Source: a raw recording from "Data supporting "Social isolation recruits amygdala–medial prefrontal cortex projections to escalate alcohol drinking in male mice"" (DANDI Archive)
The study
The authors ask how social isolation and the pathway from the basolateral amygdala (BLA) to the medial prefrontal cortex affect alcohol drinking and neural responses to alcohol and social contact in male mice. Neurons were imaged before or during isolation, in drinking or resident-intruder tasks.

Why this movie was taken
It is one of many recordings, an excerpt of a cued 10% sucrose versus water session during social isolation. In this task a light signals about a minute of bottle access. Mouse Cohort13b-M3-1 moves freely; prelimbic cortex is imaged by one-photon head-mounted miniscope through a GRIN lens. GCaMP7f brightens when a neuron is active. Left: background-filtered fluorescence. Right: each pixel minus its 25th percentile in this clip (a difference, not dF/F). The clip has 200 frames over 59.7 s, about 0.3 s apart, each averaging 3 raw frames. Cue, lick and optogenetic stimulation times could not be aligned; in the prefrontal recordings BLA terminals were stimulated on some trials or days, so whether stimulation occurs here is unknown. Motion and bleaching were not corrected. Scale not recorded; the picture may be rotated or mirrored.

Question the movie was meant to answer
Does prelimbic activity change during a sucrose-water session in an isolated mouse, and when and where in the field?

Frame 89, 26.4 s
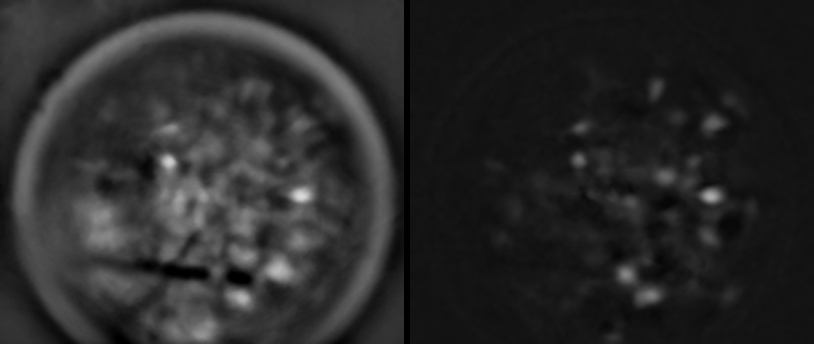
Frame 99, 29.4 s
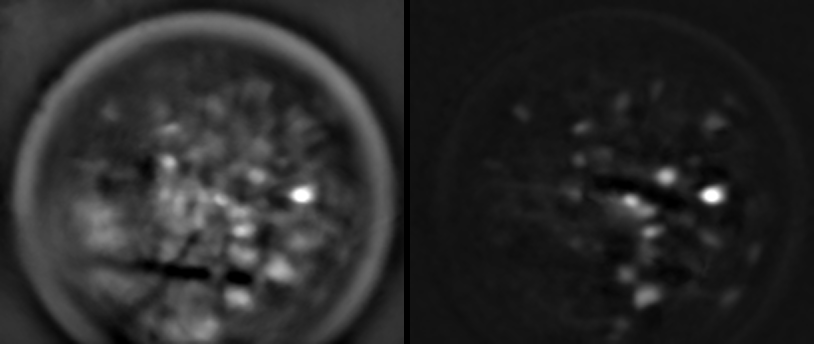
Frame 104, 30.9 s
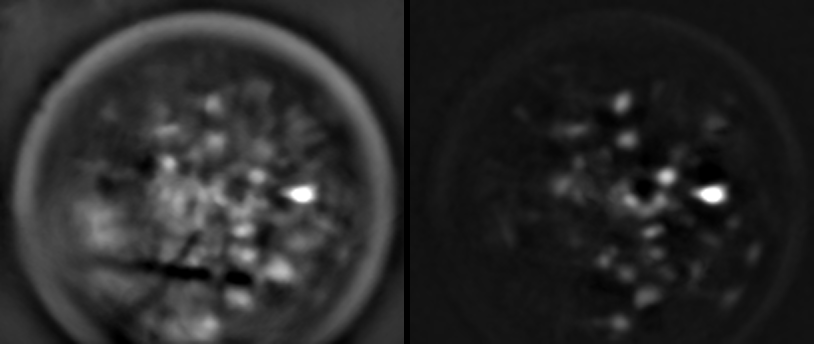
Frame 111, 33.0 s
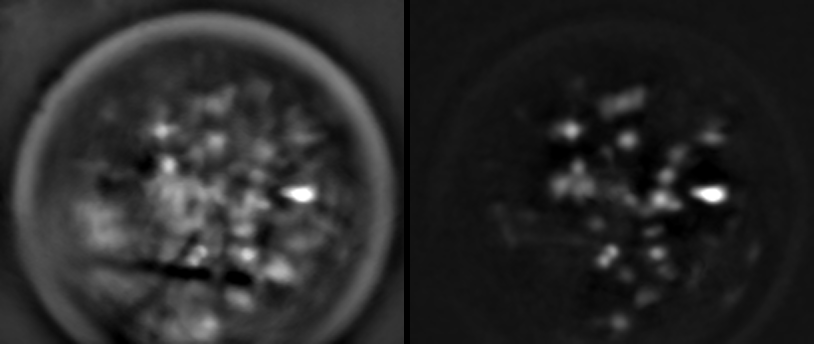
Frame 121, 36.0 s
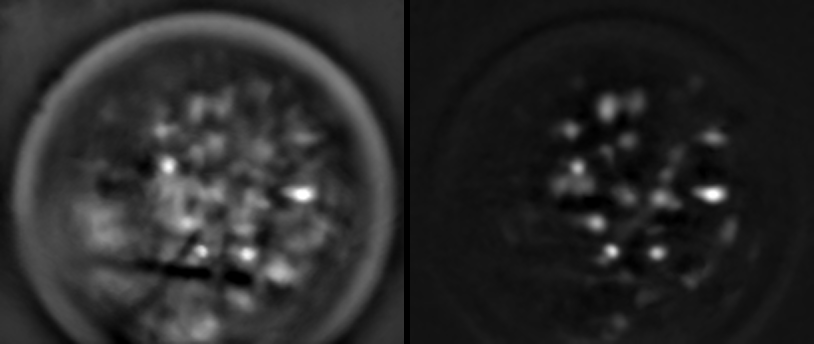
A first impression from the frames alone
Abrupt recruitment of many scattered neurons at 30.0-31.8 s that then holds. The notes count clearly bright sites rising from 13 at 30.0 s to 19 at 30.9 s and about 27 by 31.8 s, then holding. New cells lie far apart and are compact in the filtered view. The lens rim stays faint while they start, and vessel lines appear only from 32.4 s, so movement is a weak explanation. This is the only multi-site onset in the clip that looks sharper than the usual turnover. Inference: a shared input such as the cue, bottle access, an arousal change or BLA drive reached a subset of prelimbic cells. Some cells, such as the far-flank neuron's central neighbour, decline at the same time, so the event is selective. It occurs once, and no event times are available.

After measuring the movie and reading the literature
Scattered cells swap together mid-clip, near chance
At about 30 seconds some 16 of 77 bright spots in a mouse's prefrontal cortex brightened while 15 others dimmed and the head was still; the change is real signal, but such a coincidence is close to what these spots would produce by chance, and its cause is unknown.

The test that would give a cause cannot be run: cue, lick and laser times for this session are missing. The test of unusual synchrony was run, and came out mostly against the claim.

What is seen: around 30.0-31.5 s, 16-17 of 77 sites in the prelimbic field brighten, and 15 of 77 dim. Eleven of 16 risers reach half-rise within those 1.5 s. This is the clip's highest riser count, but it is an exchange of active cells, with almost no net gain. The reported 13 to 27 count was not reproduced, and the group has largely faded by 46.5 s after a partial rebound.

Chance predicts much of this. With sites shifted independently in time, the expected maximum is also 16 risers (p=0.59), and 11 onsets in 2.1 s is also typical (p=0.66). Of 40 related p-values, three fall below 0.05 without correction. Ten added synchronous cells would usually be caught, six would not, so a small shared input remains possible.

Motion is unlikely. The field moves little. Some measurements went the other way: the blur and zoom terms change sign slightly, a zoom term is high for the whole tissue, and the vessel box sharpens. But quiet tissue shows no zoom, and the vessel sharpening disappears when changing cells are masked.

A drinking bout is a plausible, untested cause. In the five other movies, large onsets are enriched 1.8-fold after lick starts, robust to leaving out any movie. Yet only 8 of 12 starts and 2 of 5 movies show it individually, both significant movies from one mouse. This clip's head-still run, 27.9-38.4 s, resembles the same mouse's still run during a logged bout. Stillness also occurs without licks, and the cells that rose here were not especially lick-active in the earlier session.

The inferred schedule puts the cue near 9.8 s, making a cue or laser onset at 30 s less likely, but Methods call intervals randomized.

Lick-bout modulation of prelimbic neurons is already known (PMC3622888) and this paper reports average sucrose-bout responses. Nothing new is established. I claim only this exchange, in one clip of one mouse.

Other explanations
1. A drinking bout or settled pause, about 30%; untested here. FOR: pooled large onsets in the other movies are enriched 1.8-fold after lick starts and 2.4-fold after the larger sucrose bouts (0 of 4,000 shifts as large), and pooled enrichment survives leaving out any one movie. The rim is free of jerks 27.9-38.4 s, this clip's only such run of 3 s or more; in the same mouse's other movie the longest such run, 13.2-27.3 s, lies inside a logged bout (13.1-29.5 s). AGAINST: 4 of 12 lick starts show no enrichment and only 2 of 5 movies are significant alone, both from one mouse; windows were chosen after looking at peaks. In the same mouse a second 3-s run (27.9-31.2 s) extends beyond licking, and rec_16131721 and rec_16131715 have long still runs without logged licks. Jitter is lower in licking in 3 of 5 movies only (p=0.025-0.05; others 0.46, 0.60). Registered to the same mouse's earlier movie, riser sites are not more lick-active than others (p=0.37; onset tests 0.76, 0.45) and the riser map matches its lick map weakly (r=0.09, 91st percentile).

2. Cue or bottle arrival at 30 s, about 4%. Inferred schedule: cues in four other clips fit a 123.0-s grid, and this clip starts exactly 1,230 raw frames after the same mouse's trial-3 clip start, suggesting a cue near 9.8 s. Against that inference: Methods give randomized 53-73-s intervals and this session could not be aligned. Cue enrichment is absent for large onsets (threshold 30-40, 0-2 s) but present for small ones (about 1.5-fold, p=0.01-0.07).

3. Laser onset at 30 s, about 2%: the paper's protocol runs from cue to bottle retraction; laser state unlogged.

4. Motion or focus, about 3%: see measurements for and against above.

5. Display processing, about 1% as sole cause: 7 of 16 risers lie within 30 px of a faller, where a band-pass surround could exaggerate the exchange; 5 of 16 are more than 40 px from any faller.

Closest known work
PMC3622888 (opened in part), nearest: about 25% of rat mPFC neurons modulated around lick bouts in one task, licking-modulated cells mostly rostral prelimbic. Same: bout-related prelimbic activity. Differs: rats, electrodes, logged licks. Left as new: nothing established; only an unaligned episode in one mouse.
PMC13633117 (opened in part): same task and dataset, bout-aligned mean sucrose responses; differs in averaging and alignment.
PMC8277349 (opened in part): five heterogeneous mouse dorsomedial prefrontal ensembles in a head-fixed Pavlovian sucrose task; differs in task and alignment.
PMC4375994 (search abstract only): rat mPFC inactivation reduces intake of the richer sucrose; not an imaging match.

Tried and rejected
- Synchrony beyond chance: 40 p-values, 3 below 0.05; not established. Circular shifts introduce a wrap point; my sites are local maxima, not extracted sources, so one cell may count twice or two as one.
- Whole-field motion or focus: unlikely, with the contrary zoom, blur and vessel measurements reported.
- Movement driving the lick enrichment: onset rate was not higher near rim jerks in 4 of 5 movies; it was higher in rec_16131742 (0.31 against 0.22).
- Still rim as a general lick marker: rejected as unreliable.
- Same-mouse cell matching: failed to support the lick reading.
- PROCESSING: averaging three raw frames (0.3 s) blurs onset order and could make staggered onsets look joint within 0.3 s, but not create the rise over about 2 s. Subtracting one fixed percentile per pixel cannot create a temporal step, though it affects which sites cross a bright threshold. Excerpting 60 s of about 67 min limits the baseline and means rarity was tested only within this clip. Spatial band-pass filtering could exaggerate neighbouring falls and rises. One-photon depth projection can merge cells.

